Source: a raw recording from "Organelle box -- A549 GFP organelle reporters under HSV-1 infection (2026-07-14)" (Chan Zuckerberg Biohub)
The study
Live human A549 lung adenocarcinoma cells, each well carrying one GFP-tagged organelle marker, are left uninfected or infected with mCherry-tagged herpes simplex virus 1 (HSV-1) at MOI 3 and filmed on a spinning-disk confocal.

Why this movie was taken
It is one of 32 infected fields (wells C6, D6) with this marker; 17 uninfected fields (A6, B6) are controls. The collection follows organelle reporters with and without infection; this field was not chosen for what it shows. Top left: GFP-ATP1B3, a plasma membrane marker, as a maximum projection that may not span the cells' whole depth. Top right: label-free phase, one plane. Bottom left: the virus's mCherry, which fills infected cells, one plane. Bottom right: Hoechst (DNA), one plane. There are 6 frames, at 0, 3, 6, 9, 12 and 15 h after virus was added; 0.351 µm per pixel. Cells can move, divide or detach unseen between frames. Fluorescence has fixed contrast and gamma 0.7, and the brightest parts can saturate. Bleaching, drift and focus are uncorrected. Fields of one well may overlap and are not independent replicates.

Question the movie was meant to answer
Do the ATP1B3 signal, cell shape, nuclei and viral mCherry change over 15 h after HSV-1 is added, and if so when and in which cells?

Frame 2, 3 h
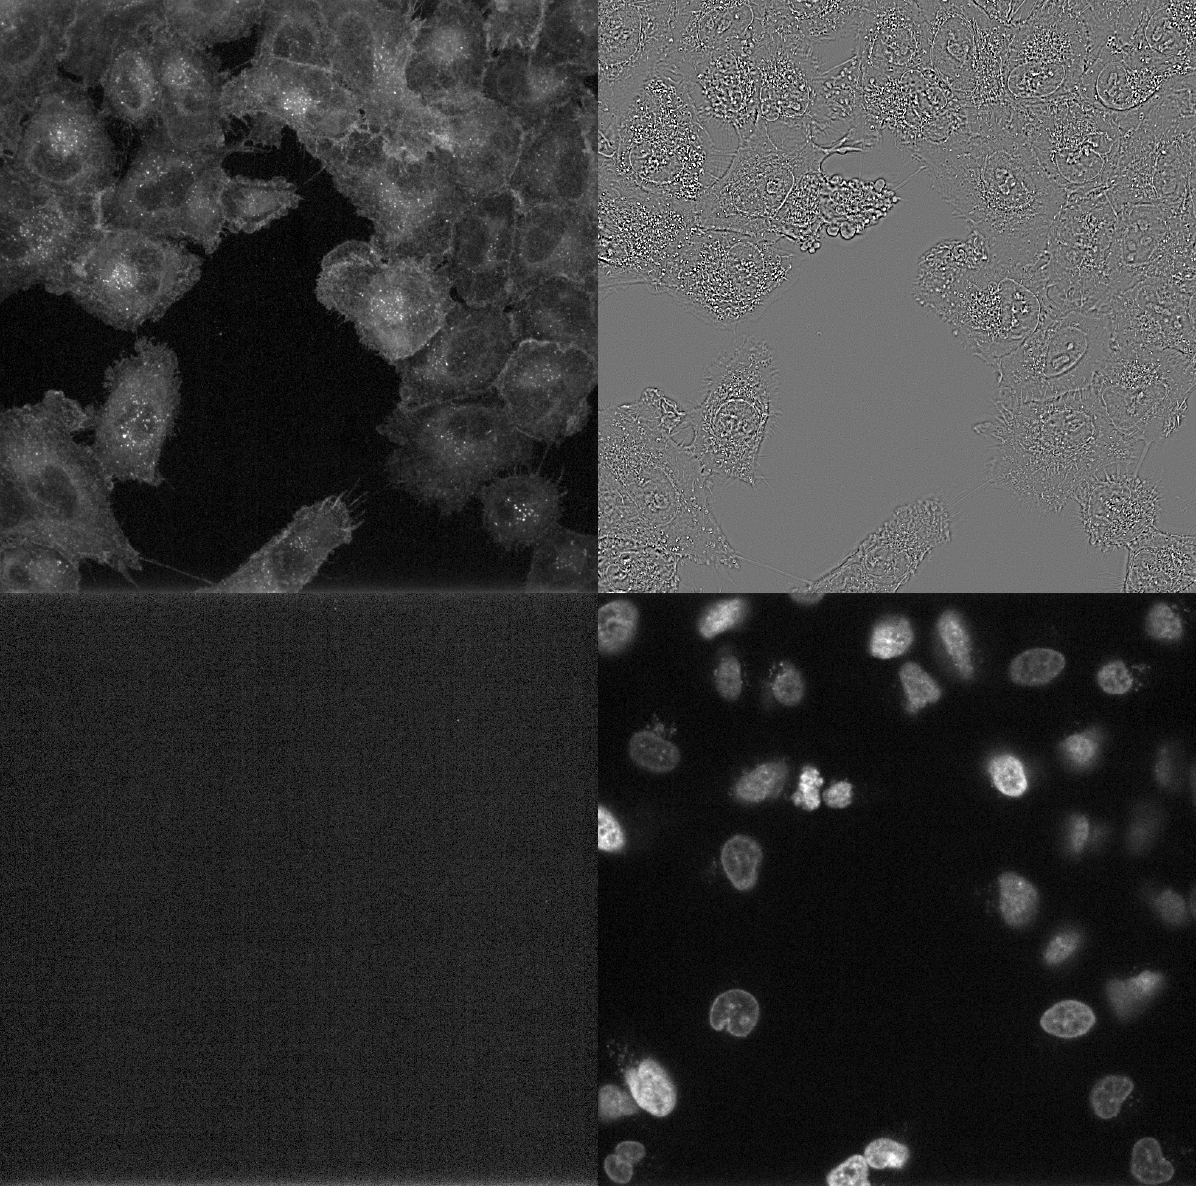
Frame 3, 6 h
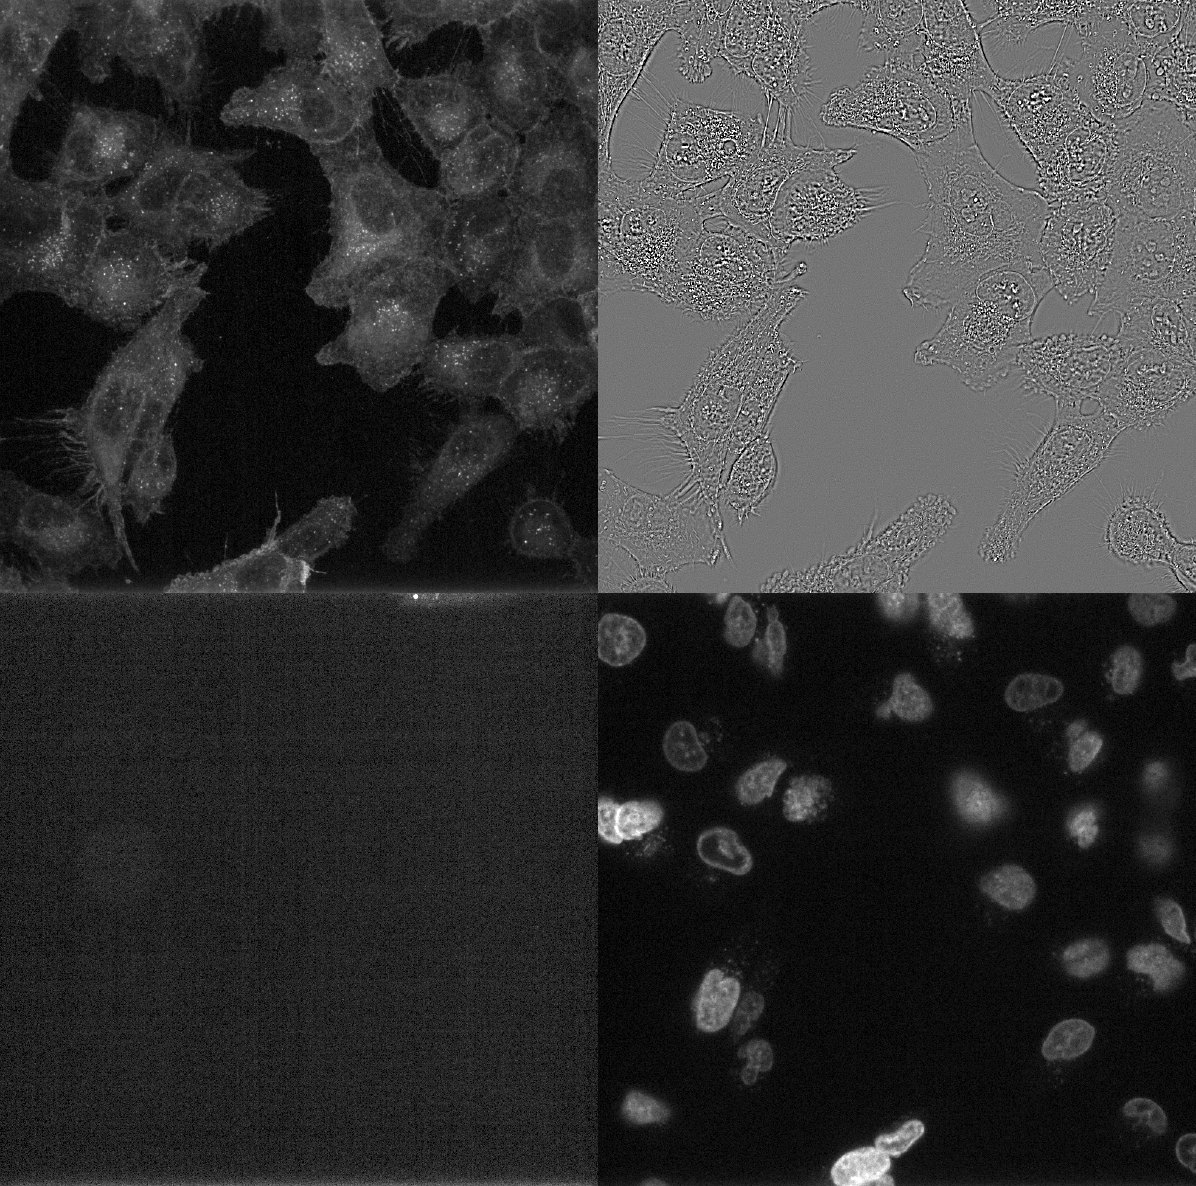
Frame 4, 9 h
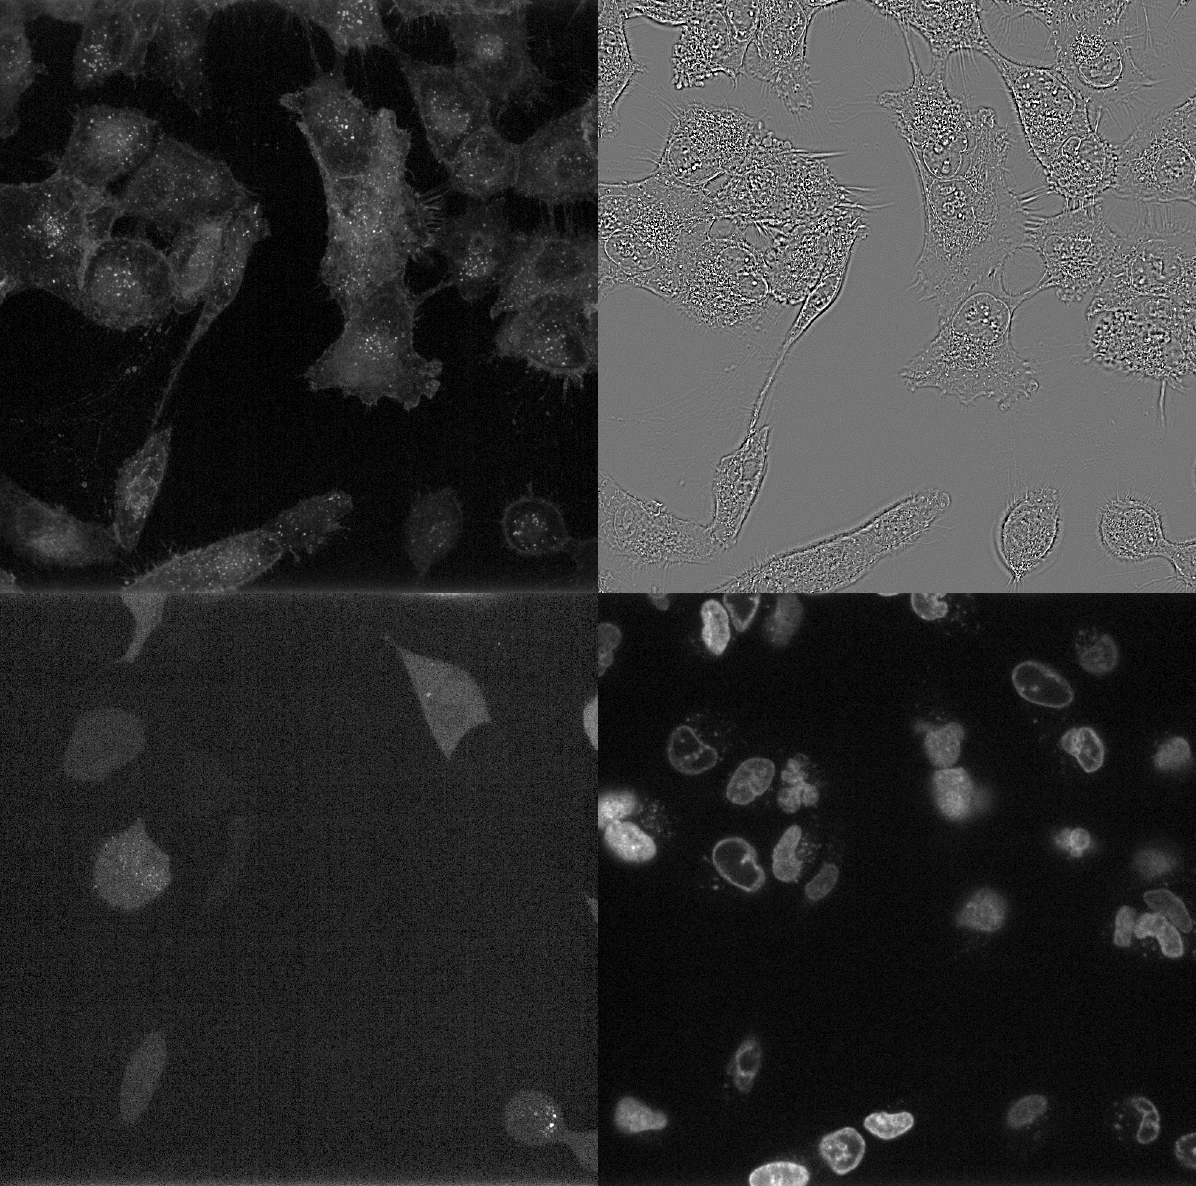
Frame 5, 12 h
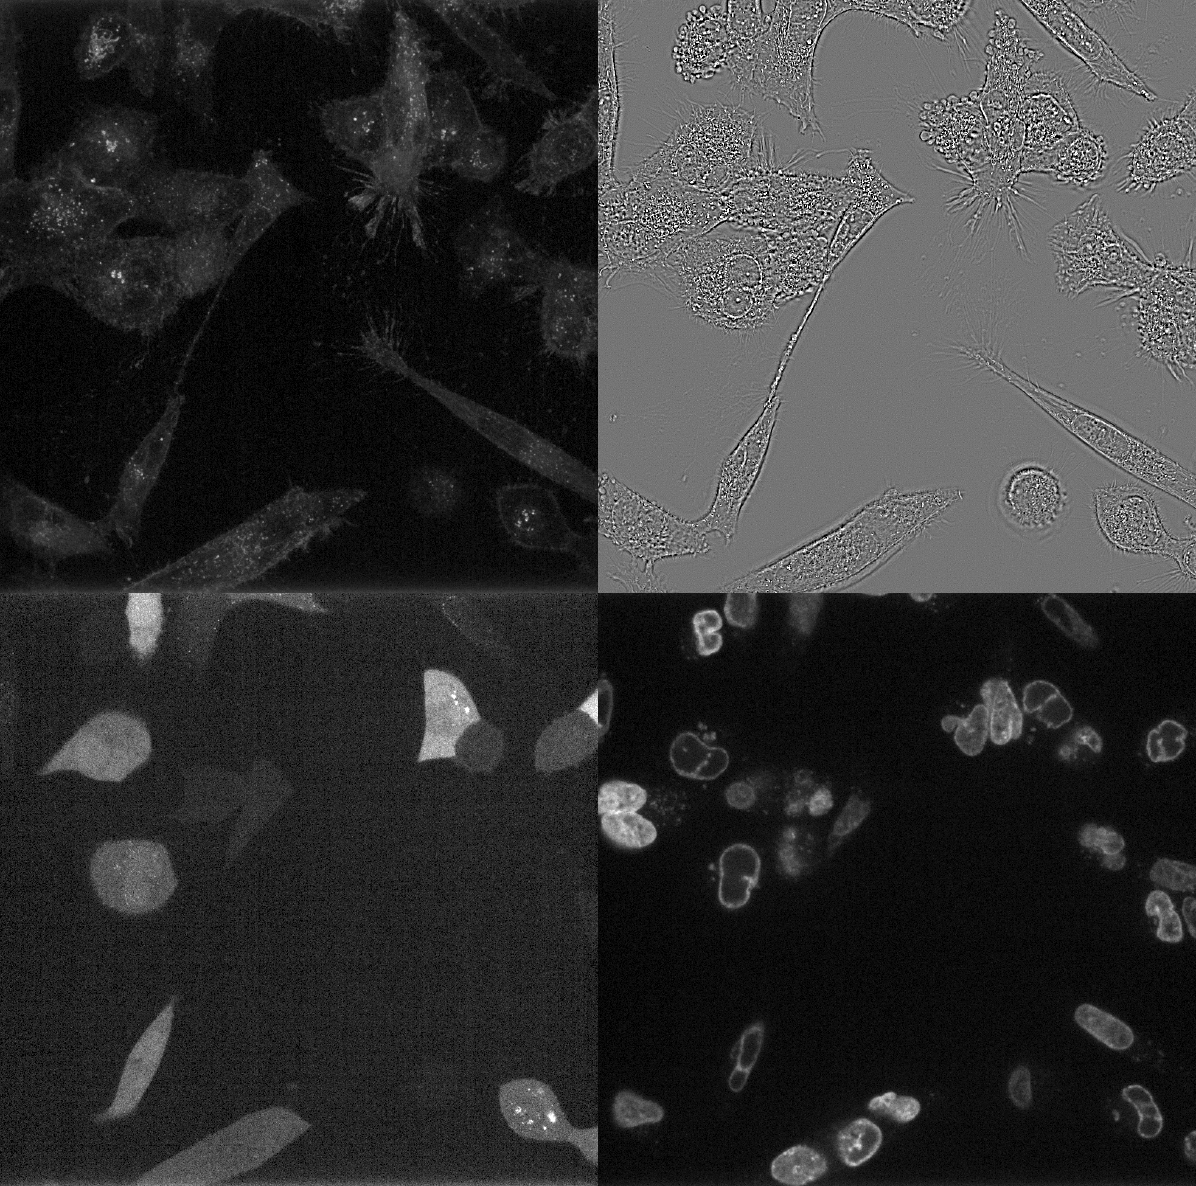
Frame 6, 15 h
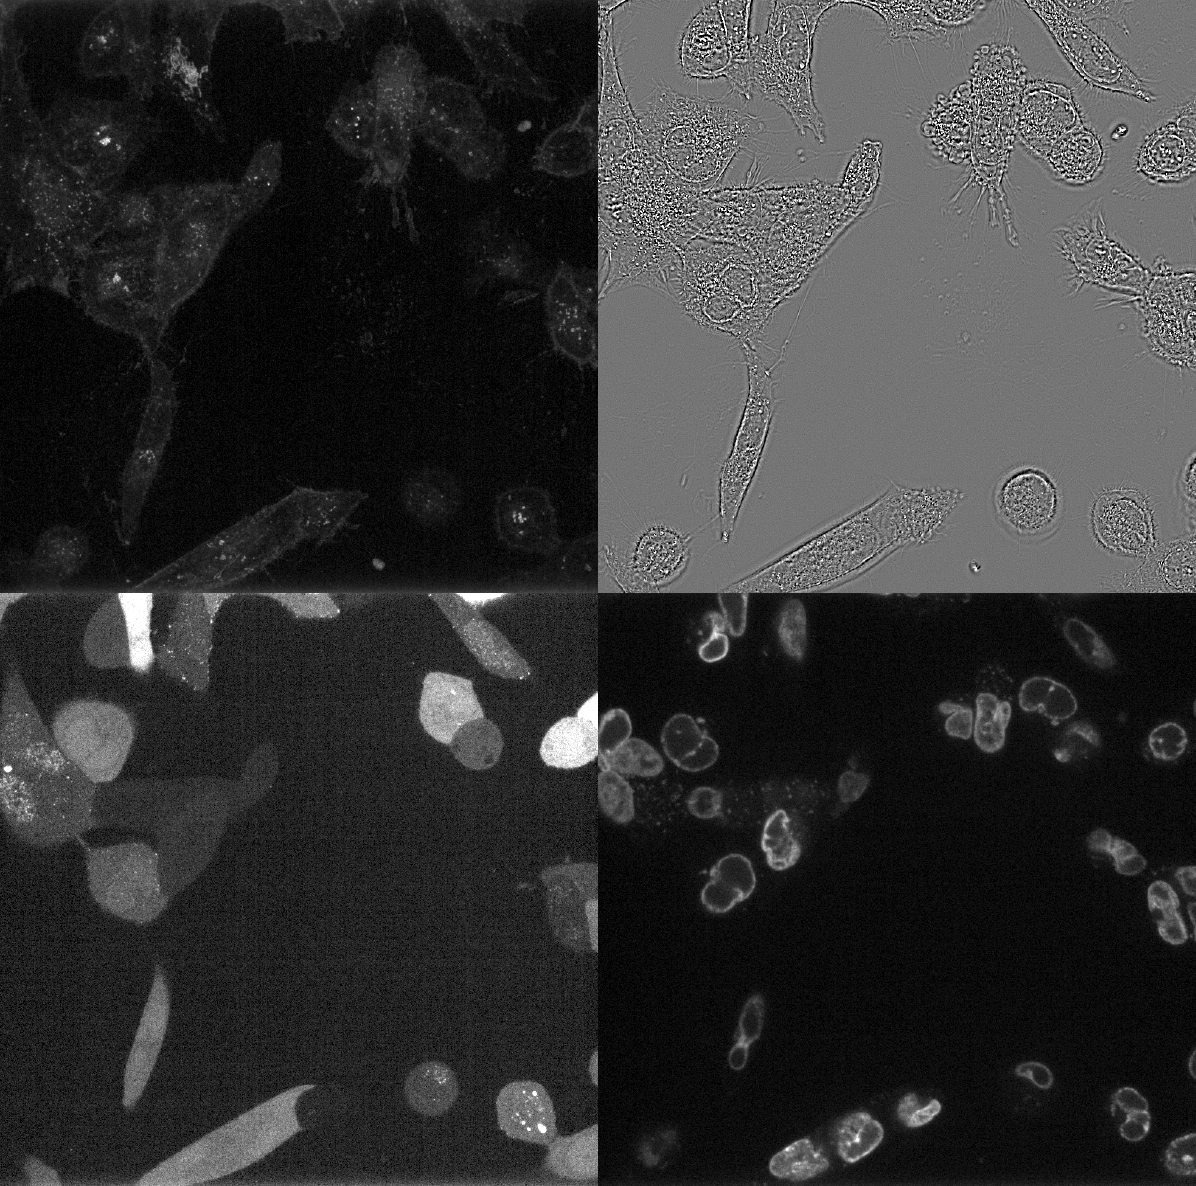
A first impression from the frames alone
Chromatin is displaced before viral mCherry can be detected. Seen: the upper-right nucleus is partitioned and the lower-right nucleus hollow at 6 h without visible mCherry, and both lie in positive cells by 9 h. A lower-edge nucleus repeats the order (clumped at 9 h, positive at 12 h), and a central negative cell shows rims and septa at 15 h. Known: HSV-1 replication compartments push host chromatin aside. Inference: viral DNA synthesis outpaces reporter accumulation, so many 'negative' cells are probably infected and Hoechst may be the earlier readout. Single-plane focus and the normal rimmed look of some nuclei limit this.

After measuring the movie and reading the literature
DNA changes rarely precede the virus's red marker
Of four herpes-infected cells said to have displaced DNA before turning red, only one truly lacked measurable red signal, and across three infected fields cells with no measurable red showed no clear excess of changed nuclei over uninfected cells once focus was matched.

The tests the claim needs came out against it or cannot be run. With focus matched, mCherry-negative nuclei in infected wells are no more often rimmed than uninfected ones (20/97 vs 16/78). Among the strictest negatives 1/122 is strongly rimmed, against 0/255 controls. A replication-compartment stain, frequent frames and z-stacks are not available, so what starts first is untested.

HSV-1 replication compartments push host chromatin to the nuclear rim (established). The first reader proposed that this shows in Hoechst before viral mCherry does. Of the four named cases, one holds. The upper-right nucleus at 6 h has several voids and no measurable mCherry (z = 0.1), then is hollow and bright by 9 h. The lower-right nucleus at 6 h and lower-edge nucleus at 9 h are changed, but their mCherry already lies at or above the top of the uninfected range (z = 2.6 and 3.4). The central 'negative' cell at 15 h is clearly positive (z = 34); the fixed display hid it.

Some measurements favour a lead. Lenient label-hidden scoring gave 11/74 negatives against 1/74 controls, though strict scoring gave 2/74 against 0/74, and both of those carried mCherry above the control 99th percentile. A post hoc extreme cut gave 7/152 against 0/255, still 7/97 against 0/78 with focus matched, but it fell to 4/137 and 1/122 as the definition of negative tightened. That trend points to the detection limit.

Order is mixed. Of 29 linked nuclei that turned red, 8 had a raised ratio one frame before and 20 at first positivity; 9 turned red without it. Sharp predecessors did not differ from sharp controls (8/23 vs 8/33, ratio p = 0.70).

Could imaging produce it? In part. Hoechst and mCherry are single planes, rim contrast climbs steeply with sharpness in both groups, and gamma and fixed contrast hide faint mCherry. The GFP projection is not involved. Three-hour frames cannot order events closer than that.

My reading (inference, about 0.8): chromatin displacement and reporter become visible within about a frame of each other, in no fixed order. Most nuclei do turn red by 15 h (80 of 88), so many earlier 'negatives' were probably infected, by then or later, but Hoechst did not single them out. This applies to the three infected fields measured, from two wells.

The record reports none of this. The nearest paper opened, PMC6832731, already shows compartment growth concurrent with chromatin displacement in live cells; reporter onset is known to spread over more than 3 h (PMC5671993). What would be new, the order relative to this reporter, is not established.

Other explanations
1. Chromatin displacement truly precedes reporter in a minority of cells: about 0.15. For: upper-right nucleus; lenient scoring 11/74 vs 1/74; rc10 > 1.84 in 7/152 vs 0/255. Against: strict scoring 2/74 vs 0/74; 1/122 vs 0/255 with m2 <= 1.3; sharp predecessors do not differ from sharp controls. As a rule for most cells: below 0.05 (21/29 linked predecessors not hollow).
2. Focus and cell geometry alone: about 0.05 as sole cause, but certainly contributes. For: rc10 climbs with sharpness in both groups (controls above sharpness 0.2: 15/45 flagged; below: 1/210). Against: named nuclei go on to full hollowing, and very hollow nuclei belong to bright mCherry cells (74/76 with m2 > 40 are flagged).
3. Infection or bystander stress changing nuclei without viral DNA synthesis: not testable here, included in 1.
4. Slow-maturing or late-expressed mCherry: would create a lag; promoter not stated in the record, not testable.

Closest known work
Nearest: PMC6832731 (Aho 2019; passages opened): live Hoechst-stained Vero and H2B-ECFP B cells, EYFP-ICP4 HSV-1, MOI 5; compartments enlarge from about 4 h (Vero) and after 7.5 h (B cells), concurrently with chromatin marginalisation. Same: live imaging of the same displacement. Differs: compartment marker, 5-10 min frames, no cell-filling reporter, so reporter lag is not addressed. Left as new: only the order relative to this mCherry in A549, which these data do not establish.
PMC8673650 (opened): spinning-disk, Hoechst, VP26-mCherry at 4, 8, 12 h; chromatin-empty regions grow. Differs: separate time points, no negative cells scored.
PMC5671993 (opened): CMV-driven mCherry-NLS HSV-1, MOI 5; onsets mostly 100-300 min, spread over 3 h. Differs: Hoechst used to mark nuclei in the passages read.
PMC7948757 (opened): MOI 3 dual reporter, wide stage variation. PMC6570482 (opened): single-cell heterogeneity, abortive cells. PMC13757682 (review, opened): marginalisation with compartments. PMC5378911: search listing only.

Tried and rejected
- Judging 'negative' by eye on the fixed display: the 15 h cell with m2 15.7 looks dark.
- The rc10 > 1.84 cut as proof: post hoc, and fades when negatives are defined strictly.
- Rim/core ratio alone: rises with focus and can be fooled. Among the 12 highest 'negatives' are a bright neighbour arc (C_6_5, 12 h) and nuclei that look much like controls. It does detect visible cases: 74/76 nuclei with m2 > 40.
- Linking over 3 h is uncertain; several pairs show spillover or possible mismatch (7, 16, 28).
- Crop scoring was only semi-blind: I had seen the movies, and bright neighbours give context.
- Nuclei, frames and fields of one well are not independent and many cuts were tried, so p values are descriptive.
- Not possible here: ICP4/ICP8 staining, frequent frames, z-stacks, promoter identity.

